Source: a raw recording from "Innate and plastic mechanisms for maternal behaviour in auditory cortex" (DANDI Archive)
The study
Isolated mouse pups emit ultrasonic distress calls, and virgin females can learn to retrieve them while co-housed with a mother and litter. The authors imaged calcium in excitatory or inhibitory neurons of female auditory cortex during pure tones, pup calls and tempo-morphed calls, to ask how much call sensitivity is innate and how experience and oxytocin shape it.

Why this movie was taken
It is one of many recordings, from naive and pup-experienced females, made to measure responses to different inter-syllable intervals; it was not selected for its content. In vivo two-photon imaging, left auditory cortex of a co-housed (experienced) C57BL/6 virgin. The calcium indicator (type not recorded) is in inhibitory neurons and brightens as calcium rises with firing. Tempo-morphed pup calls were played, but sound times are not stored, so changes cannot be tied to a sound. The session label includes "71b", listed as a prototypical call; the morph order is not given. One grey panel, 228 frames, about 0.26 s apart, 0-58.11 s, from raw frames 50-283 of 820. A 7-frame (1.8 s) running mean and 1.3 px smoothing blur fast events; fine flicker is photon noise, which is strong here. Fixed contrast, no motion or bleaching correction, scale unknown, orientation possibly rotated or mirrored.

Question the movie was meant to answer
Do inhibitory neurons in the auditory cortex of an experienced female change brightness while morphed pup calls are played, and if so which ones and how?

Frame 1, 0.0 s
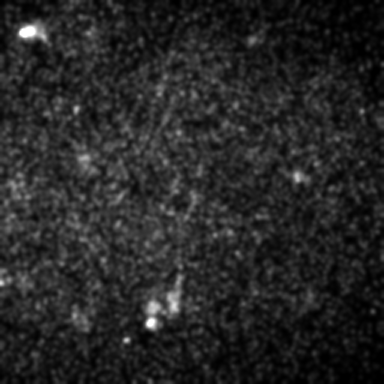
The labelled cells are inhibitory, GABA-releasing interneurons in the auditory cortex of a virgin female who has lived with a mother and litter. In cortex generally, such cells are a minority scattered among excitatory neurons, and their sound-driven firing shapes how strongly, how long and to which sounds those neighbours respond. Firing opens voltage-gated calcium channels, calcium binds the indicator, and the cell brightens, then fades over a second or so as calcium is pumped out. The experiment asks whether pup calls with altered syllable timing engage these cells after maternal experience, which may shift the balance of inhibition and excitation.

At the start, most of the network reports little calcium. A few compact cell bodies stand out: a very bright one near one corner, a small cluster that includes an elongated cell tapering into what is probably a dendrite, and several fainter ones. The weak haze between them is probably out-of-focus dendrites and axons, mixed with photon noise. A single frame cannot separate firing from strong indicator expression, unhealthy calcium-loaded cells or autofluorescent deposits, so the brightest cells are not necessarily the most active. Dim cells could still be present at rest, and only change over time will reveal them.

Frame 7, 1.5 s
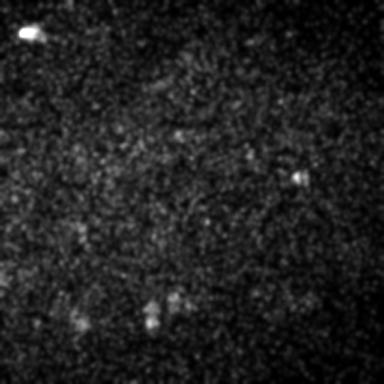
The elongated interneuron in the cluster loses signal along with the process taken to be its dendrite. The process is clear until about 0.5 s, weak by 0.8 s and lost in the background by 1.0 s, while the soma dims by nearly half but stays visible. Both stacked bodies beside it fade too, each by about a third. One reading is calcium being cleared after firing that began before the movie; a thin dendrite, with its large surface for its volume, generally clears calcium faster than a soma.

A slight shift of the brain through the thin focal plane is at least as likely. Over the same second, the very bright corner cell's side extension changes shape and the isolated cell on the opposite side gains a fainter lobe, while both cores stay bright. The isolated cell is a little brighter by 1.5 s, but no cell shows a convincing rise in calcium, so there is no clear inhibitory response yet.

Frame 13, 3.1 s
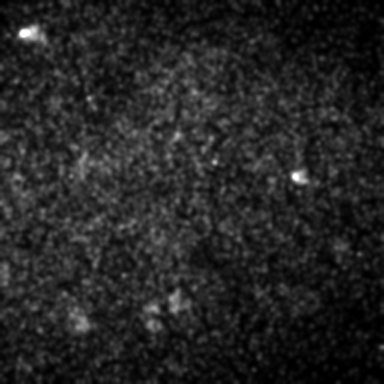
The interneurons still show no network-wide calcium change; cells move in opposite directions. In the cluster, the lower of two stacked bodies keeps losing the signal it began to lose before 1.5 s, falling by another half until it is about as dim as the one above it. Its steady decline over nearly three seconds suits calcium clearance, slowed by the 1.8 s averaging. The adjacent elongated cell instead recovers by about a third and looks longer and more compact.

The isolated cell makes the largest gain, brightening by more than 40% as its fainter lobe fills in, so firing there is possible. A faint pair of spots between the cluster and the field's centre is lost by about 2.6 s, as a thin, weak streak sharpens nearby, possibly a neurite, and the corner cell's outline shifts again. Firing should brighten a soma within a stable outline, so altered shapes in well-separated cells favour slight tissue movement through the focal plane, with noise contributing. A call-evoked inhibitory response remains undemonstrated.

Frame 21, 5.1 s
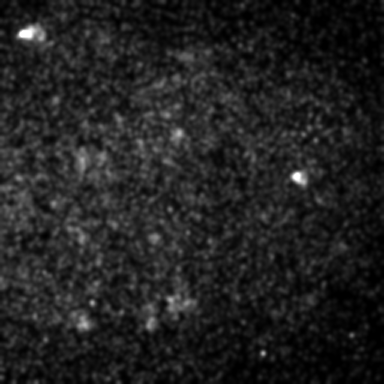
Three inhibitory cells gain signal within about a second and a half, the first hint of activity shared between separated neurons. A faint interneuron near the field's centre, the central candidate, changes from a thin, weak mark at 3.1 s into a compact, soma-like spot by about 4.1-4.4 s and still holds that signal at 5.1 s. The near-side cell beside the cluster brightens by about a third to a peak near 4.4 s, and the isolated cell edges up until about 4.6 s. Modest firing could load these somata with calcium, though the averaging smears the onsets. The central candidate also becomes rounder as it brightens, so a soma drifting into focus is equally possible.

The cluster does not join in. The upper stacked body loses nearly half its signal, and the elongated cell weakens while a second spot appears beside it, away from the stacked pair. This outer cluster cell is probably a neighbouring soma rather than part of the elongated cell. Such mixed changes still favour slight tissue movement over a shared response.

Sharp puncta that appear abruptly, hold steady and vanish are probably single-frame noise stretched by the averaging.

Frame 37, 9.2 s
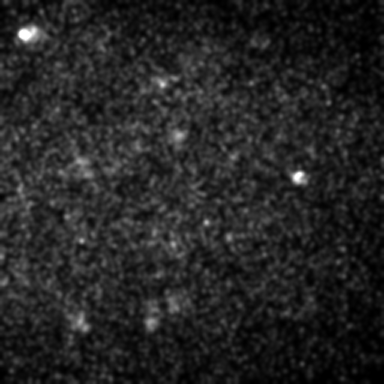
The strongest new sign of possible firing is in a previously inconspicuous interneuron above the central candidate. It is no more than a weak streak at 5.1 s and hard to find at 7.2 s, but a compact spot stands out by 7.9 s, sharpens by 8.4 s and holds to 9.2 s, with a short extension that may be a neurite. Spiking could have loaded its soma with calcium.

However, other cells change around the same time. The isolated cell dims, loses its side lobe, then returns as a rounder, brighter body, and the corner cell's core also rounds up. In the cluster, the lower stacked body recovers while its neighbour loses one lobe. These mixed changes of shape again favour tissue movement through focus.

The central candidate dips near 7.2 s and returns in the same place, so the earlier appearance now looks less like one brief transient and more like a resident soma with varying focus or repeated weak activity.

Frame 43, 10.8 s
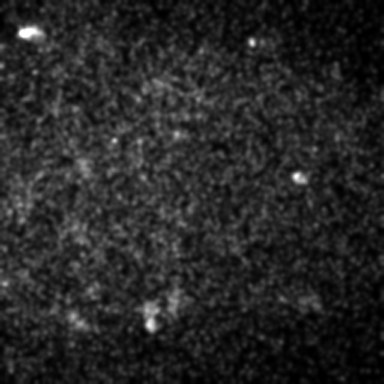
The two stacked interneurons in the cluster now give the clearest candidate calcium rise. The lower body is already climbing when the interval opens: it has been rising since about 7.7 s and triples its signal above the surroundings by 10.8 s. The upper body holds until 9.2 s, then nearly doubles within a second. Both stay in place. The lower body's three-second climb outlasts the averaging, so sustained firing fits better than one brief burst, and slow drift into focus remains possible. They may be two neurons active together or parts of one cell sharing a calcium signal.

Their rise is not shared by all cells. The interneuron above the central candidate dissolves into diffuse streaks by about 10.0 s, and the central candidate shrinks to a weak spot. Calcium clearance could explain both losses, but the elongated cell strengthens, the corner cell stretches out again and a faint patch emerges on the far side of the field, so a focus shift bringing the stacked pair into view is not excluded.

The sharp punctum beside a faint body near the edge appears abruptly at 9.7 s and holds, so it is probably noise rather than firing.

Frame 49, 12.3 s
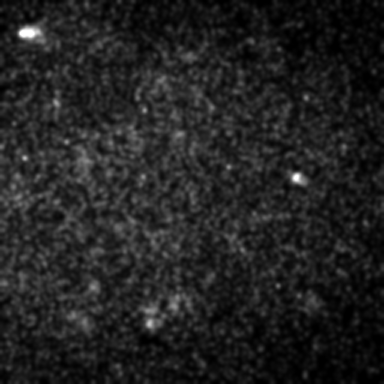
The stacked pair in the cluster is losing the calcium signal it gained before 10.8 s, as a bout of firing would predict. The upper body drops first, returning close to its earlier level by 11.5 s, while the lower one dims gradually and by 12.3 s has lost about a third of its peak, without moving. The lower body's whole rise and fall spans about five seconds, which suits a spell of spiking followed by calcium clearance, so the pair remains the best candidate.

It does not fade alone. The near-side pair of spots loses contrast, and the elongated cell's signal spreads into patches. Yet other cells run the opposite way: the faint patch on the far side is strongest near 11.8 s, and a dim body between the near-side pair and the field's centre brightens until 12.3 s. A common fall in activity would not do this, so the focal plane is probably still shifting. The corner and isolated cells keep bright cores while their side lobes weaken, which supports some movement.

The sharp punctum near the edge disappears after 11.3 s, about one averaging window after it appeared, confirming that it was probably noise.

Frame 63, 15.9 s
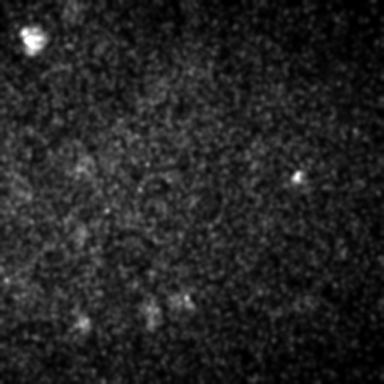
The corner interneuron produces the largest change so far, but its signal redistributes as well as grows, so firing alone is a poor explanation. It is still a flattened core with a side lobe at 15.1 s and becomes a large, lobed body within less than a second. The new brightness lies mostly toward the field's interior, while the formerly brightest part becomes just one lobe. A calcium rise could reveal more of the soma, but should not dim its original core; a different slice of the cell entering focus would do both. The averaging may also be superimposing successive positions.

Other cells brighten first. The near-side pair condenses into one spot and doubles its signal between about 12.5 and 15.1 s, the isolated cell gains about half from 13.8 s, and the outer cluster cell draws into a small bright spot. Firing could do this, perhaps with arousal before a movement. As the corner cell spreads, however, the isolated cell begins to dim and the central candidate nearly vanishes, while the stacked pair's lower body has kept fading. These opposed changes point to the tissue being displaced, probably in depth, as the interval ends.

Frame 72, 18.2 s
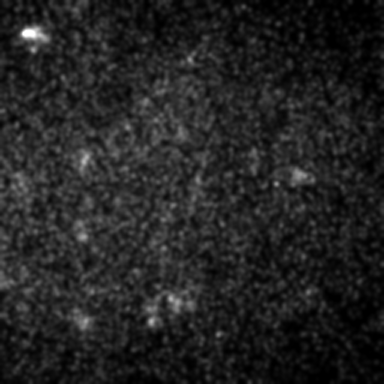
The inhibitory cells are caught in the strongest tissue displacement so far, lasting about two seconds. The corner cell's brightest part lies well to one side of its old core until 17.4 s, when the cell splits into two bands, and it is back to a flattened core by 17.9 s. The isolated cell loses about two-thirds of its signal and shifts sideways by about a quarter of a soma width, and the central candidate vanishes by 16.4 s. Distant cells changing together this abruptly, with altered outlines, fit brain movement through the focal plane far better than a sudden silence of inhibition.

One interneuron, between the corner cell and the cluster, brightens meanwhile and could be read as firing. It gains by 16.4 s, doubles its signal by 17.9 s, then narrows to a short streak by 18.2 s. Its gain lasts only as long as the displacement, so focus is the likelier cause. At 16.4-16.6 s its signal forms a ring, probably cytoplasm around a nucleus that excludes indicator, so the focal plane may be cutting through mid-soma. The cluster rearranges its bright spots without an overall gain.

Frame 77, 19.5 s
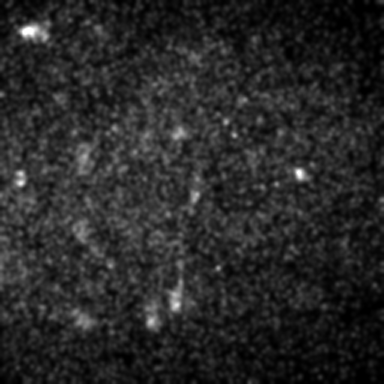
Several interneurons gain signal within about a second, the closest yet to a shared response, but much of it looks like tissue rebounding through focus. The elongated cell in the cluster draws into a compact soma and regains a thin process from about 18.9 s, probably the dendrite seen at the start. Its return in the same place favours a focus shift over calcium clearance for the loss by 1.5 s. The central candidate, nearly absent during the displacement, triples its signal from 18.4 s, and the lower stacked body climbs by about a third. A cell between the 18.2 s candidate and the near-side pair shows a slanting, neurite-like extension as its soma becomes more diffuse.

A cell at the field's edge also climbs from a haze at 18.2 s to two compact spots by 18.9 s and holds, as spiking could produce, and the isolated cell recovers by 19.2-19.5 s. Call-driven or arousal-linked firing after a movement could recruit these cells. However, well-separated cells by now sit slightly to one side of their usual places, opposite to the isolated cell's shift at 16.4 s, so a new focal slice explains their gains at least as well.

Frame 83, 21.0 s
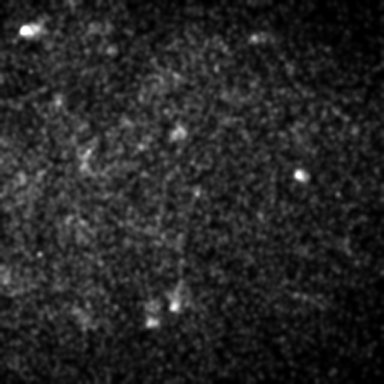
The elongated interneuron reaches its brightest state since the opening second, and its dendrite comes into view along its length. From about 19.7 s a thin process runs from the soma for several soma widths, past a brighter swelling, and thins again by 21.0 s. The central candidate peaks with it, near 20.5 s, and the isolated cell recovers fully, while thin, probable neurites appear on the side away from the corner cell. A shared burst of firing could load somata and dendrites together. Yet distant cells remain displaced in the same direction, and the sharpness of so many fine processes suggests a focal slice rich in neurites, so focus and activity cannot be separated.

The edge interneuron leaves earlier. Its two compact spots hold until about 20.0 s, shrink to a crescent by 20.2-20.5 s and are nearly lost by 21.0 s. This bright phase lasts little longer than the averaging window, so a momentary focus change is at least as likely as a small spike burst. The 18.2 s candidate shows a ring again by 19.7 s, supporting cytoplasm around a dark nucleus, before breaking into streaks by 21.0 s. The near-side pair fades.

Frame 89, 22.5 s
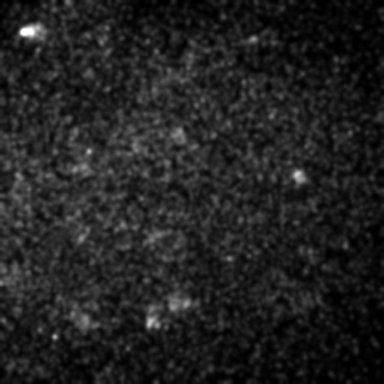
Several interneurons lose signal together rather than firing together, and the loss looks more like tissue settling back out of a focal slice than shared calcium clearance. The elongated cluster cell changes first: its compact soma weakens and its thin process is lost by 21.5 s, leaving it and the outer cluster cell as two similar lobes. Losing the process again, as by 1.5 s, suggests that this dendrite repeatedly crosses the focal plane. Over the same second, displaced cells return almost to their usual places. The isolated cell dims but stays visible.

The central candidate fades more gradually, losing over a third of its signal by 22.5 s. Clearance after spiking could produce this course, but its outline softens too. The 18.2 s candidate breaks down to a small punctum and a diffuse patch. The lower stacked body keeps the signal it regained at 18.4-19.8 s, the corner core stays bright and the near-side pair's patch persists, so excitation or bleaching has not simply dropped across the field. No inhibitory neuron shows a convincing calcium rise here.

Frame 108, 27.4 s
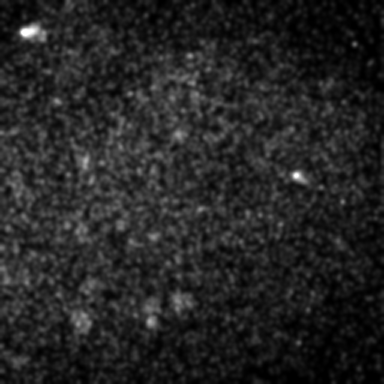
The lower stacked interneuron ends a long bright spell, another possible bout of firing: its soma, already well lit since about 19.8 s, is brightest and compact at 23.3-24.1 s, then loses nearly half its signal by 25.6 s without moving. Repeated spiking followed by clearance could produce this. However, the isolated cell also brightens by 23.3 s and dips by 25.6 s, the elongated cluster cell fades nearly to background by 26.4 s, and the central candidate falls by 24.6 s. A shared burst, perhaps sound- or arousal-linked, is possible, but the near-side cell beside the cluster brightens and gains a rounder outline as the others dip, and the corner core holds its place, so a depth shift explains more of the pattern.

The near-side cell keeps its rounded, soma-sized form through 27.4 s, so the earlier "pair" there is probably one cell body cut at different depths. The isolated cell remains a compact core, then shows a tapering extension, probably the base of a neurite entering focus. The elongated cell returns only as a diffuse patch without its process.

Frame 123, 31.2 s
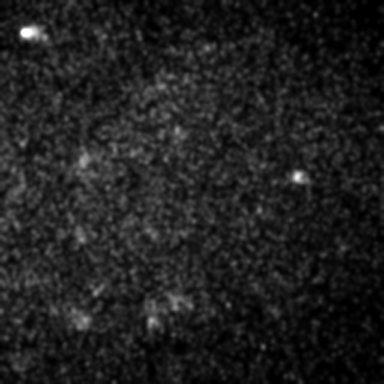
The interneuron between the corner cell and the cluster again becomes the leading firing candidate, though its changing shape keeps focus in doubt. Its soma opens into two converging arms at 28.2 s, probably cytoplasm beside a dark nucleus or the base of branching processes, and blurs by 28.7-29.2 s. Signal then builds in the same place through 30.0 s, is most concentrated at 30.7 s and weakens slightly by 31.2 s. A small burst of spikes could load the soma this way, but so could a different slice of it entering focus. The dim cell between it and the near-side cell strengthens over the same two seconds, so weak activity in both is possible.

The network does not rise with them. Near 29.2 s the isolated cell dims slightly and the elongated and near-side cells lose definition; the isolated cell then returns rounder, without its tapering extension, while the elongated cell spreads into patches. The central candidate fades after 28.7 s as the lower stacked body looks compact at 30.0 s. These staggered, shape-changing shifts favour depth movement over a shared inhibitory response.

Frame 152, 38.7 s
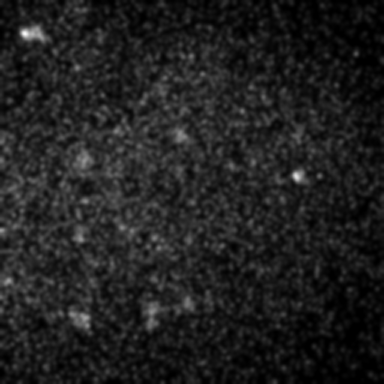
The interneuron between the corner cell and the cluster keeps its signal for about six more seconds, too long for the single small burst suggested at 31.2 s. It stays visible throughout, with a faint possible process at 33.8 s, looks most compact at 37.4 s, then softens by 38.7 s. Repeated firing could sustain this calcium, but so could resting indicator fluorescence in a soma close to the focal plane.

The cluster loses one of its members. The elongated, dendrite-bearing soma fades from about 32.5 s and is indistinguishable from background by 34.0 s, staying so to the end of the interval. The outer cluster cell does the reverse, brightening into a compact spot by 34-35 s. One cell leaving focus as its neighbour enters explains this exchange most simply.

The outer cell and the cell between the leading candidate and the near-side cell then nearly vanish around 36.1-37.4 s and reappear in place by 38.7 s, when the central candidate also strengthens. A shared calcium rise at the end is possible, but the leading candidate softens then, the isolated cell dims and the stacked pair shifts signal toward its upper body, so depth movement remains more likely.

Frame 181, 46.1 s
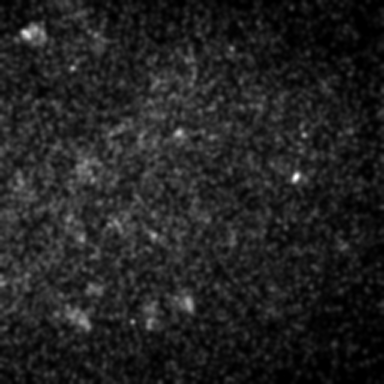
The interneuron between the corner cell and the cluster breaks its long run of signal in step with others, which favours resting fluorescence in a soma near the focal plane over the sustained firing considered at 38.7 s. Its signal persists through 41.2 s, almost vanishes at 42.5 s, is compact again at 44.8 s and spreads by 46.1 s. The central candidate and the outer cluster cell also fade near 42.5 s and recover, and the corner cell's core loses about a third of its signal between 41.5 and 43.3 s. A speckled patch, perhaps another soma or neurites, emerges near the edge. A shared pause in firing could dim several cells, but a depth shift also explains the new patch.

The outer cluster cell then becomes the best firing candidate, doubling its signal in place from 42.5 to 46.1 s, while the elongated soma beside it stays almost invisible. The central candidate and near-side cell brighten too. The isolated cell, however, falls to about half at 43.5-44.8 s and returns brighter but smaller, as the corner cell's side lobe widens. Late call- or arousal-linked activity is possible, but these changing outlines still implicate focus, and the stacked pair shows no matching rise.

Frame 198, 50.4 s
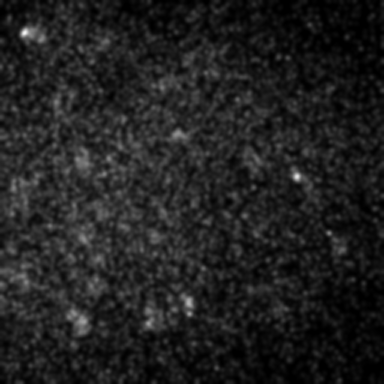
The inhibitory cells divide into two groups that change in opposite directions, which tissue movement through focus explains more easily than one shared response. By 47.6-48.1 s the near-side cell beside the cluster almost disappears, while the outer cluster cell reaches its brightest, and the stacked pair and the central candidate are well defined. The pattern then reverses: the near-side cell recovers in place to a compact soma by 49.7 s, as the outer cluster cell dims slightly and breaks into two spots and the stacked pair turns diffuse. The dim cell between the leading candidate and the near-side cell is also lost by 48.6 s and partly returns.

The near-side cell's two-second recovery could be a local burst of firing, and the outer cell's small decline could be calcium clearance after its gain since 42.5 s, but the new outlines suggest different slices of each soma. The isolated cell agrees: it widens into lobes at 47.6-48.1 s, then narrows and shows a faint tail, perhaps a neurite, by 50.4 s. The interneuron between the corner cell and the cluster stays visible until 49.7 s and only then weakens, supporting a resting soma near focus.

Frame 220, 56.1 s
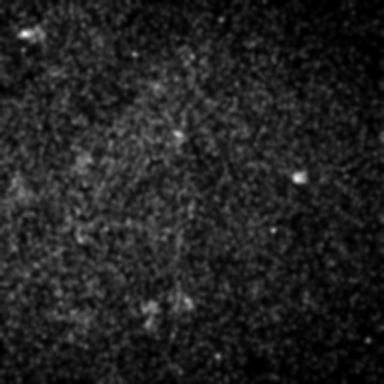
The isolated interneuron makes the clearest late gain, a possible calcium rise after a dip it shares with the central candidate. Both are at their weakest near 52.2 s and return in place by 53.2-54.3 s. The isolated cell then weakens again at 54.8-55.0 s before doubling to become a bright, round soma at 56.1 s, which could reflect renewed spiking. The central candidate is already shrinking to a small spot by then.

The near-side cell goes the other way, fading from about 53 s to a diffuse patch at 56.1 s, which could be calcium clearance after its recovery by 49.7 s. The outer cluster cell stays strong until about 55 s, then loses about a third of its signal. As it fades, the elongated soma beside it becomes faintly visible again and its long process reappears, barely above the noise, along the path last seen at 19-21 s. One cell giving way to its neighbour, with a dendrite returning, points to depth movement rather than a shared response. The isolated cell's brightening may include local firing, but it coincides with this shift, and a link to pup calls remains undemonstrated.

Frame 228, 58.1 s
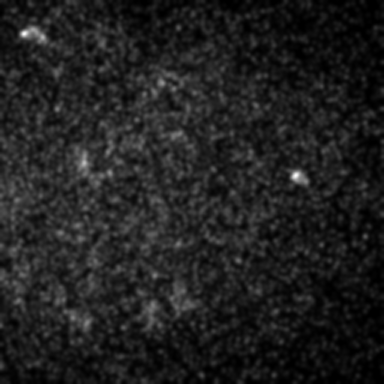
The recording ends with the inhibitory cells still changing in different directions, so no shared response appears. The interneuron between the corner cell and the cluster gains: a diffuse patch at 56.1 s, it becomes wedge-shaped by 56.8-57.1 s and a narrower, brighter streak by 57.9 s. Modest firing could add calcium there, but narrowing as it brightens suggests that another slice of the soma, or a process base, is entering focus.

The isolated cell reaches its peak at about 56.8 s and then loses about a quarter of its signal by the end. That course fits a burst of firing followed by calcium clearance, but its round body becomes oblique as it dims, so part of the change is probably focal. Meanwhile the central candidate fades after 56.3 s, the edge patch is nearly gone by 57.3 s, and the outer cluster cell and the stacked pair blur as the elongated cell's faint process disappears. The corner cell's side lobe bends into an arc.

Across the minute, local firing remains possible in several interneurons, but focus changes confound it, and without sound times none can be called pup-call responsive.

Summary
Inhibitory interneurons release GABA onto neighbouring neurons and help set how strongly and how long auditory cortex responds to sound. Their firing admits calcium, which brightens the indicator until the calcium is cleared. Here, a sparse set of these cells stays visible for much of the minute, and each changes largely on its own schedule.

The best rise and fall in a stable place is in the stacked pair of the cluster: the lower body climbs from 7.7 to 10.8 s, the upper joins after 9.2 s, and both fade by 12.3 s. The lower body is bright again from about 19.8 to 24 s. Later gains include the outer cluster cell (42.5-48 s) and the isolated cell (55-56.8 s).

The largest event is a displacement of the tissue. At about 15.5-17.9 s the corner cell is redrawn, the isolated cell dims and the central candidate vanishes; at 19-21 s well-separated cells sit to the opposite side, and the elongated cell's soma, its long dendrite and other neurites appear together. That dendrite is also present at 0.0 s and faintly at 56 s. The elongated soma is lost from about 34 s, while the outer cell beside it later brightens. Tissue moving through the focal plane probably explains much of this. Depth shifts of several microns are known in behaving mice, but usually change whole somata less than fine processes [PMC7318612], so some local firing may be mixed in.

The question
The movie answers this only in small part. Several inhibitory neurons do change brightness, but none can be called call-responsive, because sound times are missing and changes in focus resemble changes in calcium.

The stacked pair is the best candidate for firing, because both bodies brighten and fade in place. The cell between the corner cell and the cluster is weaker evidence: its gain at 16.4-17.9 s lasts as long as the displacement, and its late gain (56.1-58.1 s) comes with altered shape. The nearest to a network-wide response, at 18.5-20.5 s, follows that displacement and coincides with shifted cells and processes entering focus. Outside 15-23 s the cells' fluctuations are no more correlated than chance. Another experienced female recorded in the same way shows inhibitory cells brightening several-fold for many seconds, so strong activity can be seen with this method. Averaging could still hide brief, weak or syllable-locked responses.

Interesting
1. The two stacked bodies brighten together near 10 s, the lower one starting about 1.5 s earlier. They could be neighbouring interneurons sharing input or coupled by gap junctions, which are frequent between cortical interneurons [PMC5511827]; such a long lag fits shared input or slow drift better than fast electrical coupling. They could also be parts of one cell. Confidence in shared firing is low. A volume stack and faster imaging with a calcium-independent label would separate these, and paired recordings would test coupling.

2. The corner cell and the lower stacked body end much dimmer than they began, by roughly two-fifths and by three-quarters, while the whole field dims by only about 8% and the isolated cell ends brighter. Uniform bleaching therefore cannot be the main cause. Falling activity, as in adaptation to repeated calls, is possible, but slow depth drift is at least as likely. Confidence is good in the dimming, low in adaptation. Motion-corrected silent and sound trials would test it.

3. The corner cell saturates the display early on, so its activity there cannot be judged, and it remains among the brighter cells in another recording of the same field. It may express much indicator, fire tonically or be calcium-loaded and unhealthy. Confidence in any one cause is low. Cell-attached recording, a reference fluorophore and later histology could distinguish them.

